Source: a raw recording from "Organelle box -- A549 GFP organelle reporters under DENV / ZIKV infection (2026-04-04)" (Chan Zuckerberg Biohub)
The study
Live human A549 lung adenocarcinoma cells carrying one GFP-tagged organelle marker per well are imaged in 3D on a spinning-disk confocal, either uninfected or after dengue or Zika virus is added. For this marker, GOLGA2, there are two wells and 18 fields per condition.

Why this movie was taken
It is one field of dengue well B5 in that collection, not chosen for what it shows. Left: GFP-tagged GOLGA2, a Golgi marker, as a maximum projection that may not span the cells' whole depth, shown with gamma 0.7; the brightest parts can saturate. Right: label-free phase, one plane, reconstructed from brightfield. Five frames, at 0, 6, 12, 18 and 24 h after the first; filming began a few hours after virus was added, exact delay and dose not given. 0.352 µm per pixel. Contrast is fixed; bleaching, drift and focus are uncorrected. No channel reports which cells are infected, and the machine-predicted nucleus and membrane channels are not shown. Cells can move, divide or detach unseen between frames. Fields of one well may overlap and are not independent replicates.

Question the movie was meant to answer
What, if anything, happens to the Golgi marker and to the cells' appearance over 24 h in a dengue-infected well, and does it differ from uninfected and Zika wells?

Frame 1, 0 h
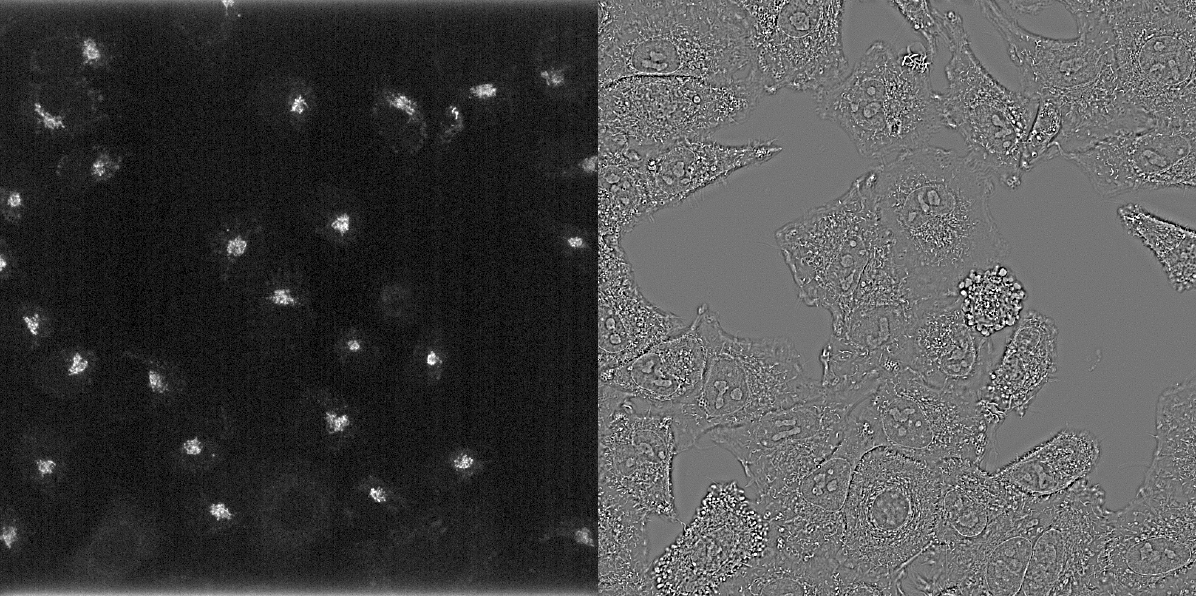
These A549 cells carry GFP on GOLGA2 (GM130), a matrix protein on the cis face of the Golgi. There it helps tether vesicles arriving from the ER and link stacks into a ribbon, which dynein normally gathers near the centrosome. Dengue depends on this pathway: in other work, it replicates on remodelled ER membranes, buds into the ER and passes through the Golgi, where its glycans are processed and furin cleaves prM. The experiment asks whether infection alters the Golgi's organisation or the cells' health.

For now, most cells keep a normal Golgi. GOLGA2 forms one compact, beaded cluster per cell, several micrometres across, beside the nucleus; one is drawn into an elongated ribbon, and a few have faint scattered puncta that may be peripheral Golgi elements or transport intermediates. Most cells are flat and spread, with clear nucleoli, in a monolayer with open gaps.

A few cells differ. A rounded cell packed with coarse granules or blebs, probably dying, and a retracted granular one show only dim haze instead of a compact Golgi, as does a well-spread cell with a large nucleus. Dispersal, low expression or autofluorescence could explain that. Without an infection reporter, none can be attributed to dengue.

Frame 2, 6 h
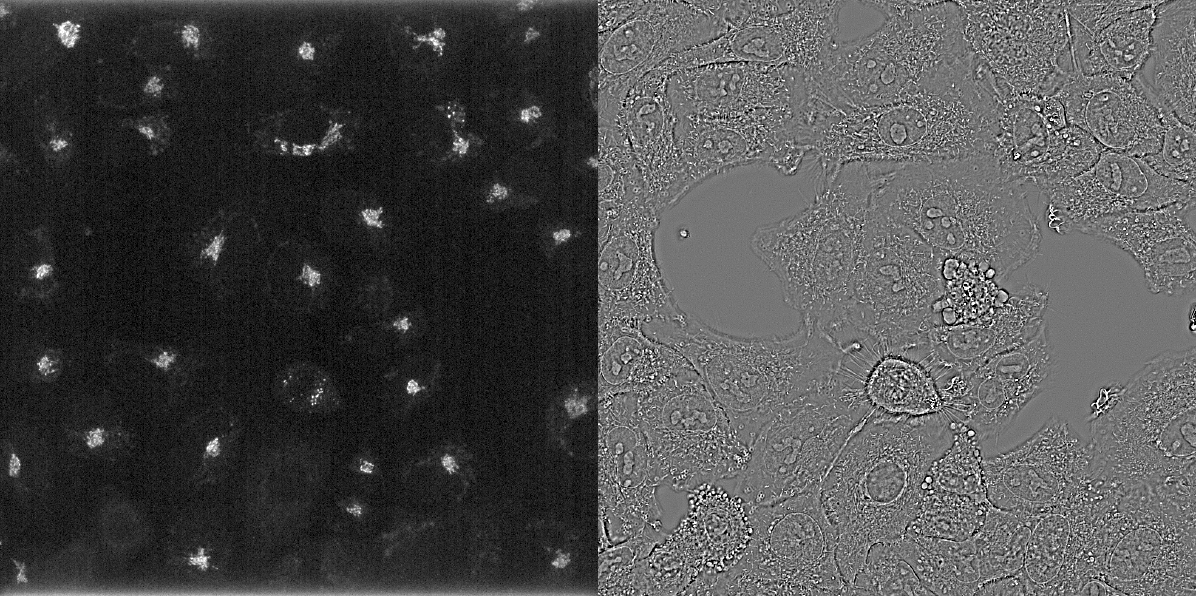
Most cells keep an intact Golgi, with GOLGA2 still in one compact juxtanuclear cluster, so there is no field-wide dispersal by 6 h. The clearest exception is probably mitosis: a centrally placed cell has rounded up, trailing thin retraction fibres to its former footprint, with no clear nuclear outline or nucleoli, and its GOLGA2 is split into small scattered puncta. In other mammalian cells, CDK1 phosphorylates GOLGA2 at mitotic entry, which favours importin-α binding, displaces p115 and helps disassemble the Golgi for partitioning (PMC6754406). Chromosomes are not labelled, so stress-induced rounding remains possible.

In a spread cell, the ribbon extends in a broken arc along one side of the nucleus; this could be normal variation or early remodelling. Elsewhere, loose GOLGA2 fragments lie close to a neighbour's compact cluster, where a slim vesicle-bearing cell already had a broken Golgi at 0 h, so this fragmentation may not be new.

The granular rounded cell has loosened into larger blebs, supporting death. The large-nucleus cell stays flat with only haze, favouring weak reporter expression over progressive Golgi loss. Neighbours have migrated and reshaped the gaps. Nothing here specifically indicates dengue.

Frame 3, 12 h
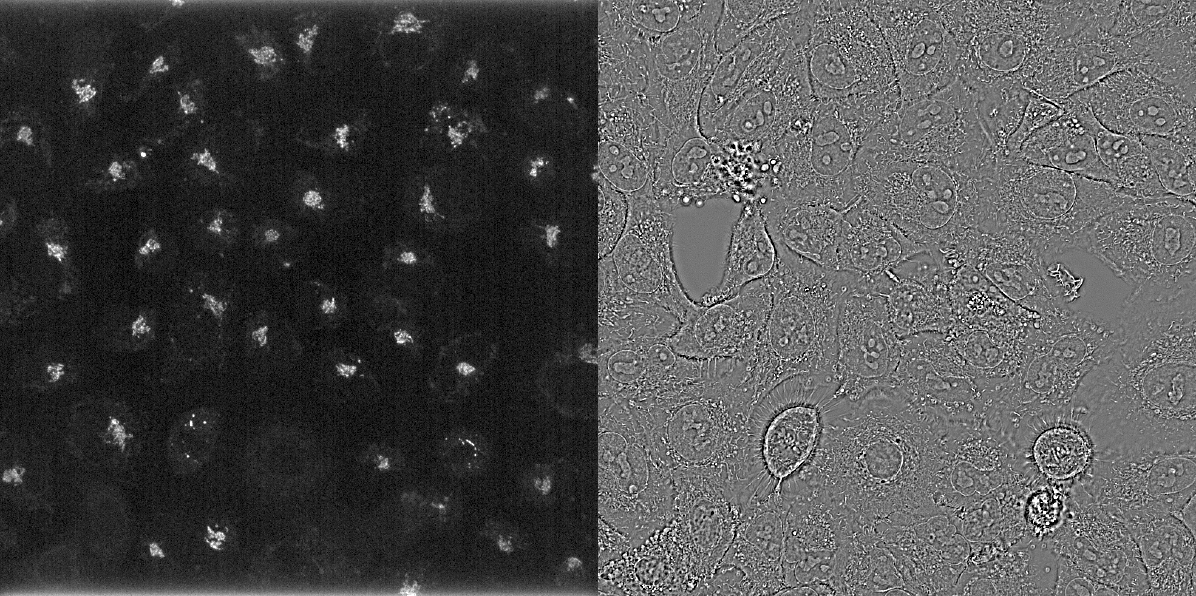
The population is still growing and closing its gaps, which argues against widespread virus-induced damage by 12 h. Spread cells now cover nearly all of the bare substrate, and the field holds more compact GOLGA2 clusters than at 6 h, through division, migration into view, or both. Nearly every spread cell keeps its Golgi beside the nucleus. The long arc seen at 6 h is no longer evident, although that cell cannot be traced securely. Loose fragments again lie beside one compact cluster, much as at 6 h; they coincide with a slim, triangular, vesicle-bearing cell overlapping its neighbour, so they are probably that slim cell's broken Golgi rather than the cluster coming apart.

Two other cells have rounded on retraction fibres, with GOLGA2 reduced to a few bright puncta, again probably mitotic disassembly. The cell rounded at 6 h has apparently respread or divided, though its outcome was not captured.

Death remains local: the blebbed body seen at 0 and 6 h has dwindled to a granular patch among spread cells, a fresh heap of granular debris lies far from it at the edge of the main gap, and a dark, shrunken cell lies beside one rounded cell. The large-nucleus cell remains flat with only haze, further favouring weak expression. None of this identifies infection.

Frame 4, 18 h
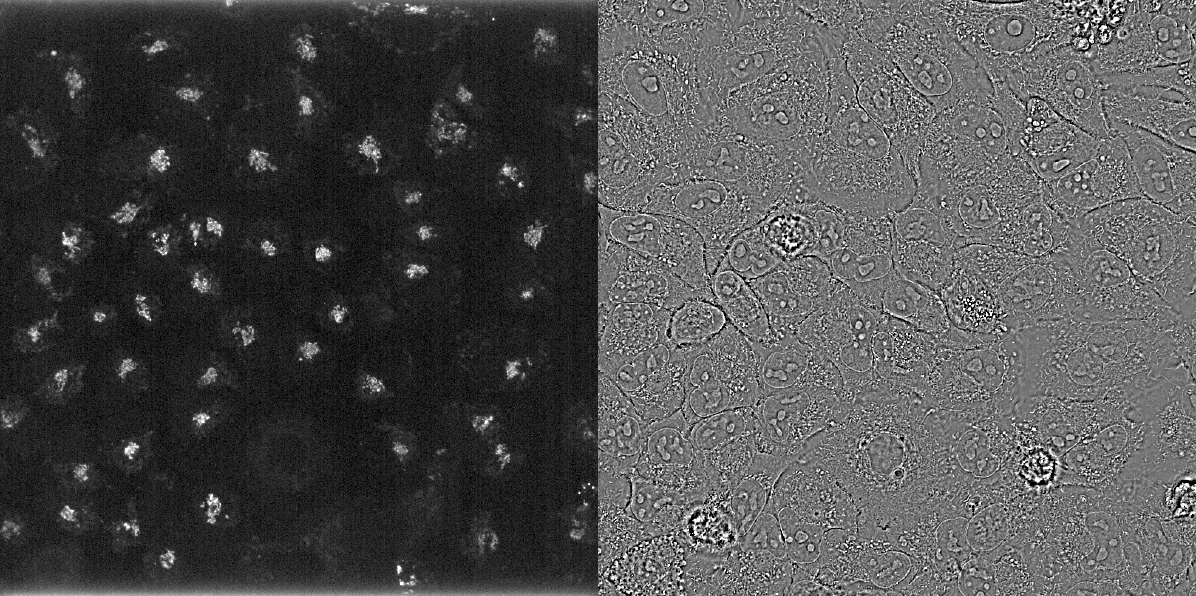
The population has kept growing into a closed monolayer, and its Golgi remains largely intact at 18 h. Cells have filled the large gaps, and the field holds more juxtanuclear GOLGA2 clusters. Both cells that were rounded at 12 h are no longer seen as such. Where one of them stood, beside the dark shrunken body, two clusters now lie close together with two neighbouring nuclei, consistent with daughters rebuilding their Golgi after mitotic disassembly, which supports the mitosis reading, although division itself fell between frames.

Some clusters are more open, with beads separating into partial rings or short pieces, though this is a modest shift across the field. Where fragments lay beside a compact cluster at 6 and 12 h, one broad, loose Golgi signal now spreads under and around the slim vesicle-bearing cell. Fragmentation at this site has thus outlasted a mitosis, but two overlapping cells share it, so whose Golgi has loosened is unclear. Dengue is one possibility; stress or normal variation are others.

Dark, granular rounded bodies are somewhat more numerous, probably dying cells or settled debris, yet growth still outweighs loss. The large-nucleus cell remains flat with only haze.

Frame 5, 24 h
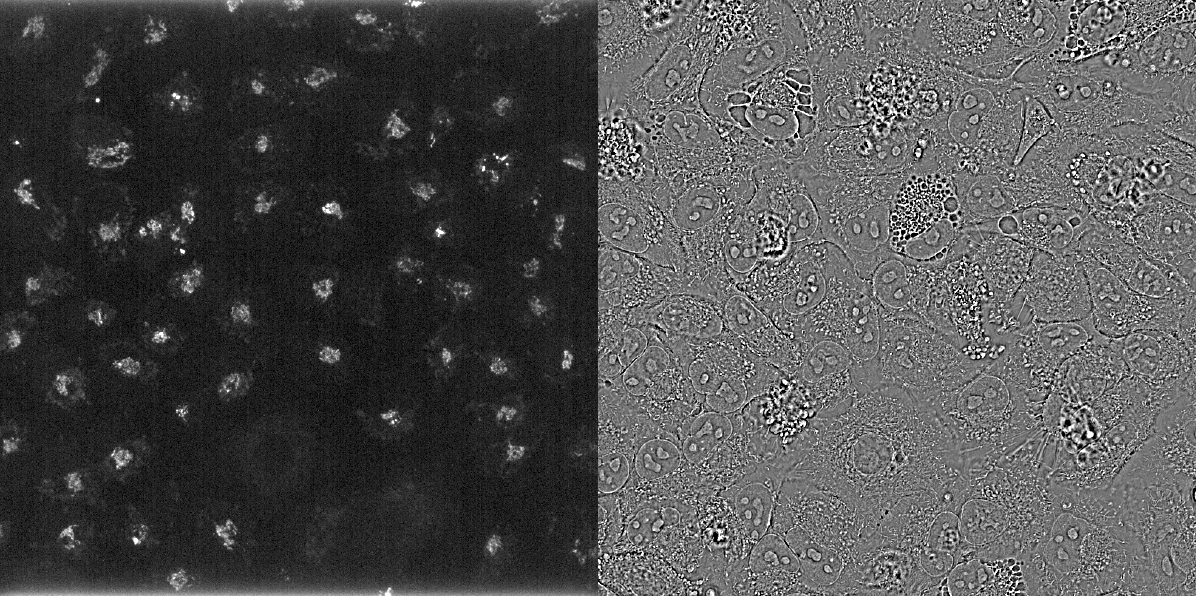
Visible damage is now widespread in a minority of cells, and in some it coincides with Golgi disruption. Several cells have newly filled with clear vacuoles that crowd the nucleus, dark granular bodies, probably dying cells, have become more numerous, and the number of Golgi clusters has stopped rising. In one heavily vacuolated cell, GOLGA2 is reduced to a few intense round puncta beside faint fragments, and bright scattered puncta lie near another vesicle-filled cell. Yet a foamy cell still has a compact Golgi, so vacuolation does not necessarily disperse it.

The vacuoles could be swollen ER or endolysosomes. Zika, a related flavivirus, causes ER-derived vacuolation in other cells (PMC6971992). Two uninfected fields filmed the same way, nearly as crowded by 24 h, show almost no such vacuoles or granular bodies, while dengue fields from this well and a second one do. Crowding or phototoxicity alone is therefore unlikely, and a dengue effect probable, although no vacuolated cell is shown to be infected.

Most cells remain spread with a juxtanuclear Golgi, but more clusters are open and ragged than at 18 h; one is a broad, open ribbon. Clusters also look dimmer, partly through bleaching or dilution, since uninfected cells dim too.

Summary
GOLGA2, a cis-Golgi matrix protein, helps tether incoming vesicles and link stacks into a ribbon, which dynein normally holds near the centrosome. At 0 h most cells kept one compact juxtanuclear Golgi in a gapped monolayer, and a few cells were already granular or dying. Through 18 h the population grew and closed its gaps; Golgi clusters nearly doubled, from roughly 28 to 52, through division, migration or both, then levelled off by 24 h. Rounded cells on retraction fibres at 6 and 12 h had GOLGA2 in small puncta, probably mitotic disassembly. They were no longer rounded in the next frame, and paired clusters and nuclei near one site at 18 h fit Golgi reassembly in daughters, though no division was caught. A site where two cells overlap kept loose fragments from 6 to 18 h. By 24 h a minority of cells had large vacuoles or foamy cytoplasm, granular bodies had increased, more Golgi clusters were open, and a few had broken into bright puncta. Most cells stayed spread with a juxtanuclear Golgi.

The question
The movie answers partly. In this field the Golgi marker is never broadly dispersed, but clusters loosen modestly by 18 h and more by 24 h, when vacuolation and isolated fragmentation appear. The 0, 6 and 12 h frames argue against early field-wide damage. Comparison fields suggest that the late change is associated with virus. Another field of this well and one of a second dengue well develop the same vacuoles and granular bodies, covering about 3–4% of the field as strongly textured cytoplasm or debris by 24 h, against under 0.1% in one field from each of two uninfected wells at similar final crowding. Uninfected clusters stay compact, so crowding or phototoxicity alone is unlikely to explain the damage; part of the dimming is shared with them. Both fields of this well become looser than at 0 h, but the second dengue well's field already had loose clusters at 0 h, so its Golgi change is less clear. One Zika field differs: its cells leave gaps, its Golgi loosens more, and it has fewer granular bodies. In other cells dengue and Zika disperse GM130 by 48 h (PMC8648732). The comparison is small, one or two fields per well, and infected cells are unmarked. The remaining fields need blind scoring with wells as replicates.

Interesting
Vacuolation and Golgi state are not tightly coupled at 24 h. One cell with large clear vacuoles has GOLGA2 in intense puncta, whereas a foamy cell with many small vesicles keeps a compact Golgi. These may be different compartments, such as swollen ER and endolysosomes, or different stages. Confidence is moderate for the contrast and for its link to dengue wells, low for the compartment. ER and LAMP1 markers with dengue NS3 or dsRNA staining would test it.

A large-nucleus cell stays flat for 24 h, with only GOLGA2 haze and no visible rounding. It could be a polyploid or senescent cell with weak reporter expression or a diffuse Golgi. Confidence is moderate that it is the same cell, low on its state. DNA content, p21 and endogenous GOLGA2 or TGN46 staining would distinguish these.

Interphase Golgi clusters loosen late here, but not in two uninfected fields that reach similar crowding. Infection or the stress it causes could weaken ribbon linkage, and loosening may be stronger with Zika. Confidence is moderate for the loosening, low to moderate for the cause, given few fields and some loose clusters at 0 h. Shorter frame intervals and fixed GOLGA2, TGN46 and viral-antigen staining in the same cells would test it.

